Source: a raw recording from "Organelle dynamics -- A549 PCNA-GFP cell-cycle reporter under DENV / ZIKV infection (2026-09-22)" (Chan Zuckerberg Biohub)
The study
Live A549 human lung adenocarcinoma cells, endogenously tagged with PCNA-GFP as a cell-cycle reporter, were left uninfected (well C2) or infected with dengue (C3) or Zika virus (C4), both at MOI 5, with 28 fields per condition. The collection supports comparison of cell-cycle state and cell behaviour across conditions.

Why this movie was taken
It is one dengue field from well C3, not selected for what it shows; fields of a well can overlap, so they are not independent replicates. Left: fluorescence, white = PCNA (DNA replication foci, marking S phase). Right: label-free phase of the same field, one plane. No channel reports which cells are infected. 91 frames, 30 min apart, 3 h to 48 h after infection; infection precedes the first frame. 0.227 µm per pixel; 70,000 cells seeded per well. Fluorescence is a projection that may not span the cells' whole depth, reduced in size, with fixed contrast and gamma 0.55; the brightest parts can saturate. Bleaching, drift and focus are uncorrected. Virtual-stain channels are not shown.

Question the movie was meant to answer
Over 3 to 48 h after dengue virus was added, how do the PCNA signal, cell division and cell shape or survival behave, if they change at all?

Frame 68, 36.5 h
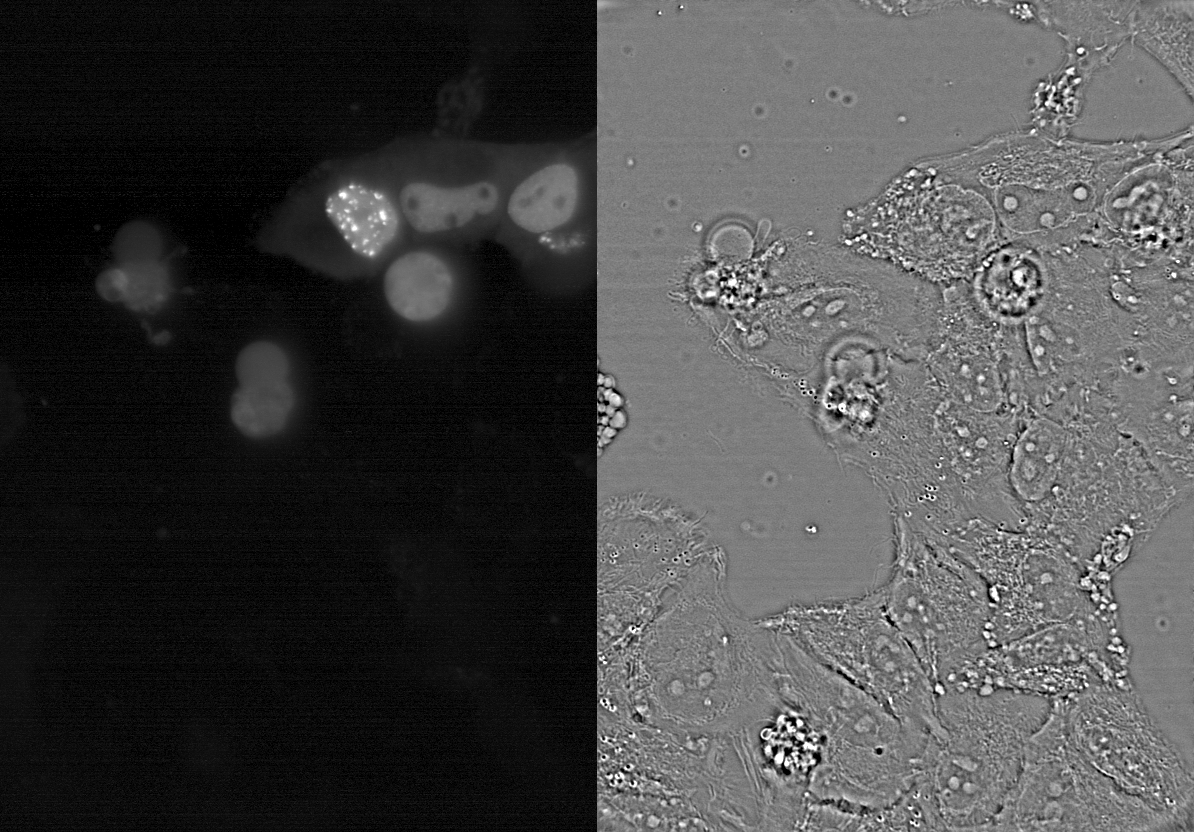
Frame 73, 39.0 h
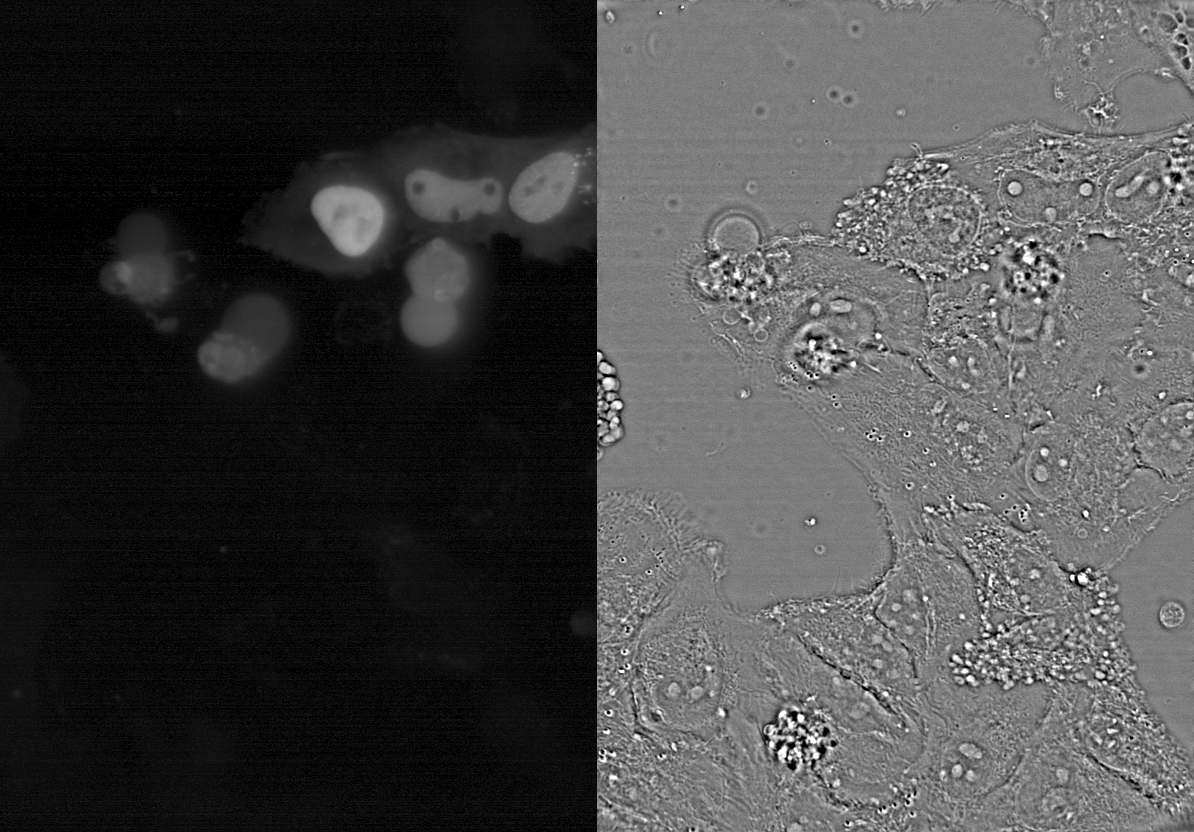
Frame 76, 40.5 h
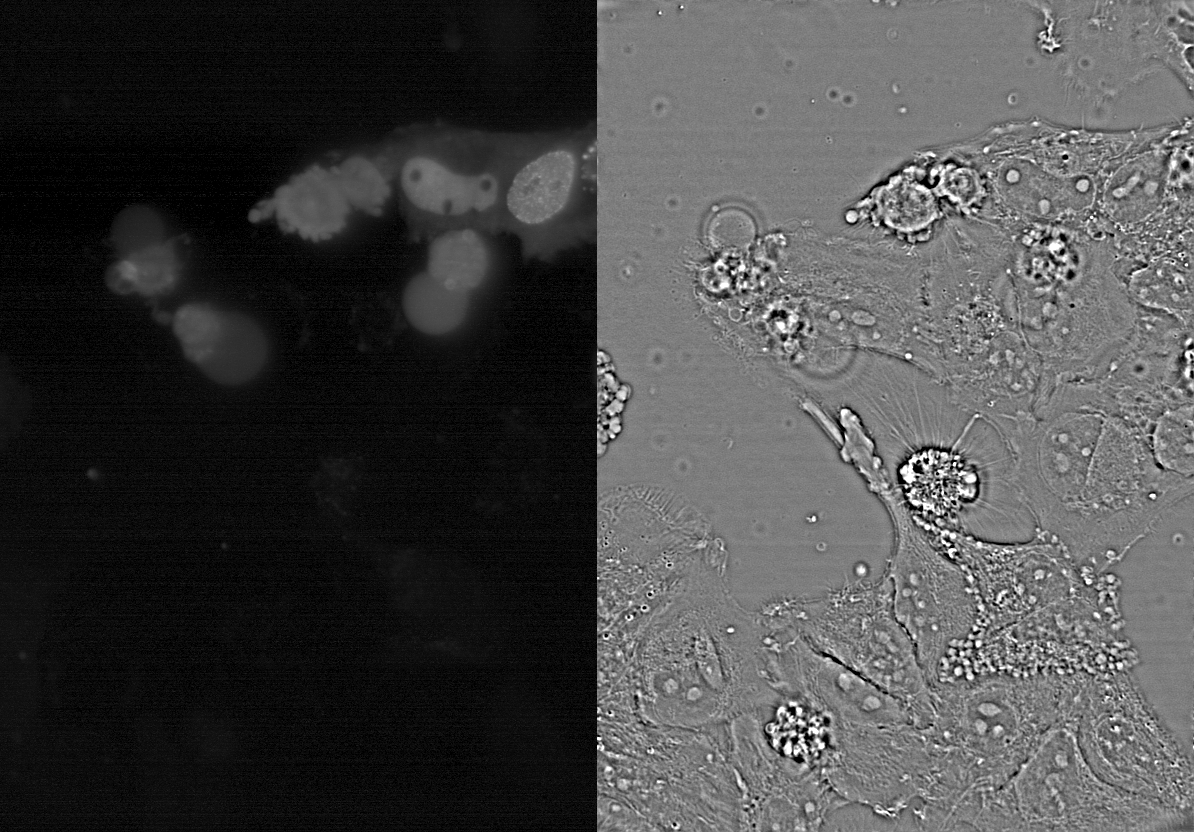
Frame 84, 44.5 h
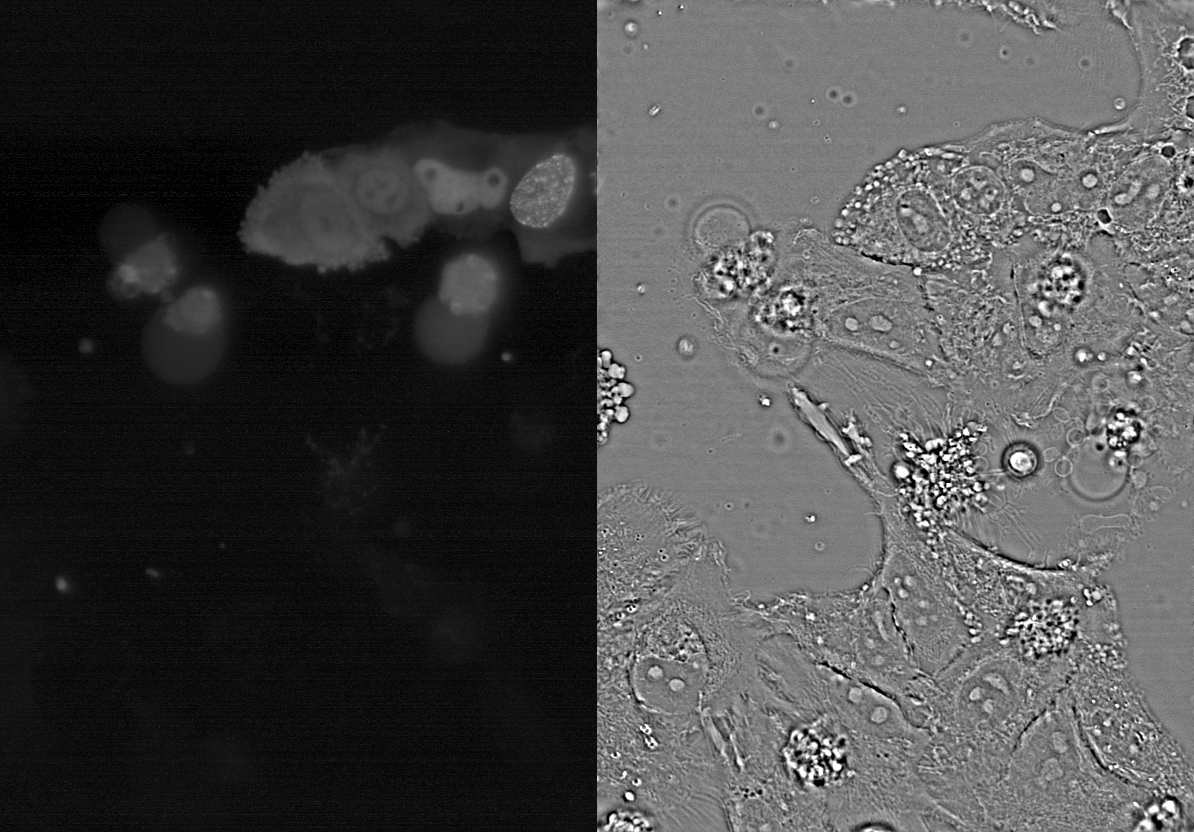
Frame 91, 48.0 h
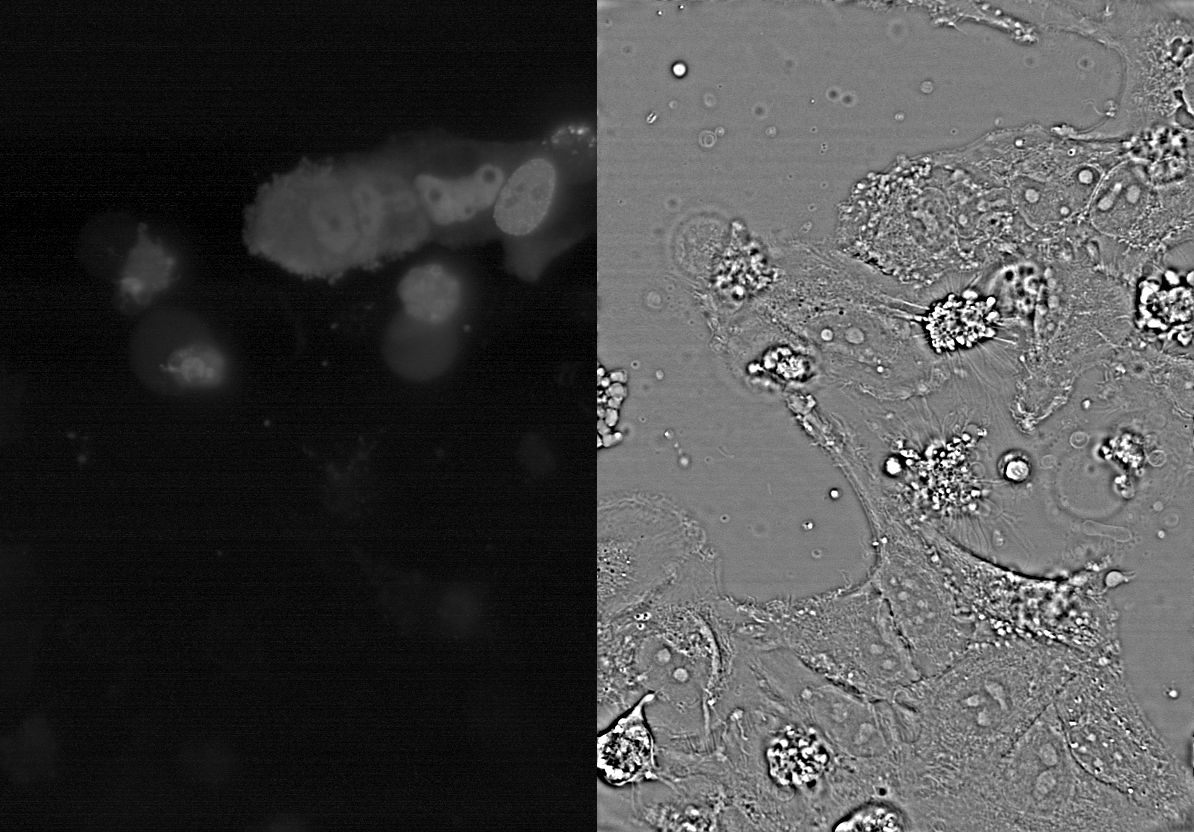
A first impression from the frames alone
One nucleus unloads PCNA in mid-S pattern, then reloads it for about 8 h without dividing. Seen: after about 12 h of fine foci, PCNA is even at 35.0 h with no coarse late-S stage. Foci return from about 39.5 h, sharpen by 44.5 h and fade by 48 h, with no mitosis between. Established: a normal nucleus replicates once, ending in late heterochromatin domains. Inference: a paused and resumed S phase, break-associated synthesis, or re-replication after loss of licensing control. If it is re-replication, DNA content should exceed 4N. No cause, viral or otherwise, is shown.

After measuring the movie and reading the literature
Some dengue-well nuclei interrupt DNA copying, then resume
In three dengue-exposed movies, 4 of about 13 scored nuclei suddenly lost the spots that mark DNA copying, stayed blank for one to four hours and regained spots without dividing, which was not seen in 8 uninfected and 3 Zika-well nuclei; whether the virus causes it is untested.

What the claim needs and lacks comes first. Telling a paused S phase from re-replication needs sequential EdU/BrdU and DNA content; blaming dengue needs an infection marker, replicate wells and blind scoring. None could be run here.

Seen. A nucleus copies its DNA once per cycle, and PCNA foci normally end as coarse late-S domains before turning even (established knowledge). In two uninfected movies, 8 of 8 clear exits did so, most followed into mitosis; one weak row was unscorable. In one Zika movie it was 3 of 3.

The reported nucleus did not. Foci lasted from 22.5 to 34.5 h and vanished within one 30 min frame (index 0.095 to 0.045) with no change in area or total signal. It stayed even for about 4 h, regained foci from about 39.5 h, peaked at 44-44.5 h (0.127) and faded by 48 h without dividing. Nucleoli stayed sharp and neighbours changed at other times. The projection, fixed display and 30 min sampling are therefore unlikely to have produced it, though the z-stack was not available.

Three more nuclei did likewise: its neighbour, weakly, before dying; one in C3_0049; and one in C3_0147, which then finished a normal coarse late S. Two dengue exits were premature without return. In all, 6 of about 15 dengue exits, in 5 of about 13 nuclei, lacked the coarse stage, and 4 nuclei regained foci. Nine exits were normal. By hand calculation from these counts, 4 of 13 against 0 of 8 gives one-sided Fisher p about 0.12; this does not establish a dengue effect. D2 and D3 are neighbours, not independent.

Inferred. Pause-and-resume fits best for C3_0147, whose pattern continues across the gap. For C3_0049 and D3, texture is mostly mid-S after reloading (1.07 and 1.01; early S 1.3-1.5), and D3 does not grow. Against this, D3 reads 1.29 at frame 74 and D2 reads 1.33-1.39, both early-like though perhaps diluted by even signal; D2 enlarges slightly; and neither shows a late stage. Re-replication or repair remains possible for them.

Cause is untested. All premature exits fall at 23.5 h or later in one dengue well; stress on protein synthesis near 24 h (PMC10653888, abstract only) is one possibility.

The record reports nothing on this. The nearest paper opened, PMC13462168, shows bulk DENV-4 DNA damage, not interrupted S phase. The searches covered only open titles and abstracts, so novelty is provisional. The next step is blind scoring of all 28 fields per condition, with nucleotide pulses around the gap.

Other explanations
1. Re-replication/endocycle after premature S exit (about 20% for D3). For: no mitosis, a 4 h gap, an 8 h second episode, the 1.29 texture at frame 74. Against: mid-S texture at frame 76 onward, no nuclear growth, 1-2 h gaps in C3_0147 and C3_0049. DNA content is needed and was not available.
2. Damage- or break-associated PCNA loading (about 15% for D3, the strongest rival for D2). For: fading without a late stage; D2 dies soon after. Against: C3_0147 runs on to ordinary late S. gammaH2AX/RPA is needed and was not available.
3. Focus, projection or display artefact (<5%). Nucleoli and outlines stay sharp and neighbours change at other times. The original z-stacks could not be checked.
4. Identity swap (<2%): shape, nucleoli and position are continuous.
5. As to cause: ordinary A549 behaviour, phototoxicity or a well effect rather than dengue (about 40%). Only 8 control exits were scored, one well per condition.

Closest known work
Opened:
- PMC13462168 (keyword passages only): DENV-4 suppresses DNA-repair genes and raises gammaH2AX from 48 h in HUH-7/Vero. Same: dengue and genome stress. Differs: bulk assays in other cells; no loss and return of PCNA foci in the passages returned; it states the damage was not seen in DENV-2-infected cells at 48 h. Left as new relative to it: the single-nucleus interruption itself.

Not opened, abstract openings only:
- PMC10653888: eIF2a phosphorylation peaks at 24 h in DENV/ZIKV, translation arrest only with DENV4; a possible cause.
- PMC3447815: live imaging of endogenous PCNA through early, mid and late S; same readout, normal programme.
- PMC7619400: without the replication checkpoint PCNA/RFC is depleted and S phase does not finish; nearest mechanism, genotoxic setting.
- PMC8871960: CRL4-Cdt2 and re-replication (rival 1).
- PMC3899331: live imaging of HIV Vpr G2 arrest; other virus and phase.
Intra-S arrest as such is established knowledge; the unlocated part is nucleus-wide loss and return of PCNA foci within one S phase in virus-exposed cells.

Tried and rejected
- Automatic on-off-on screen, six movies: 6 candidates, 3 hold by eye (D3, C3_0049, C3_0147). Zika candidate frames 53-91: foci faded, nucleus died, later 'foci' are debris. Zika candidate frames 71-86 and C3_0049 frames 64-80 were not accepted but had no dedicated close-up, so the Zika zero is provisional. The screen missed D2 (solidity filter), so its sensitivity is imperfect and control misses are possible.
- C3_0147 lower nucleus: slow fade and faint return over about 30 h, too weak.
- C3_0049 nucleus (160,305): foci dim at 41-45, recover by 47-49, gone by 51, dead by 53; not counted, never fully even in the dip.
- C3_0147 nucleus (300,280): abrupt unloading at frame 53, no return, death.
- C3_0049's returning nucleus unloads again at frame 72 and stays even.
- One control row (C2_0099, frame 34) too weak to score.
- Merged masks (>4500 px in C3_0049) ignored. No tally was blinded.
- Not run: z-stacks, remaining C2/C3/C4 fields, overlap check between fields.

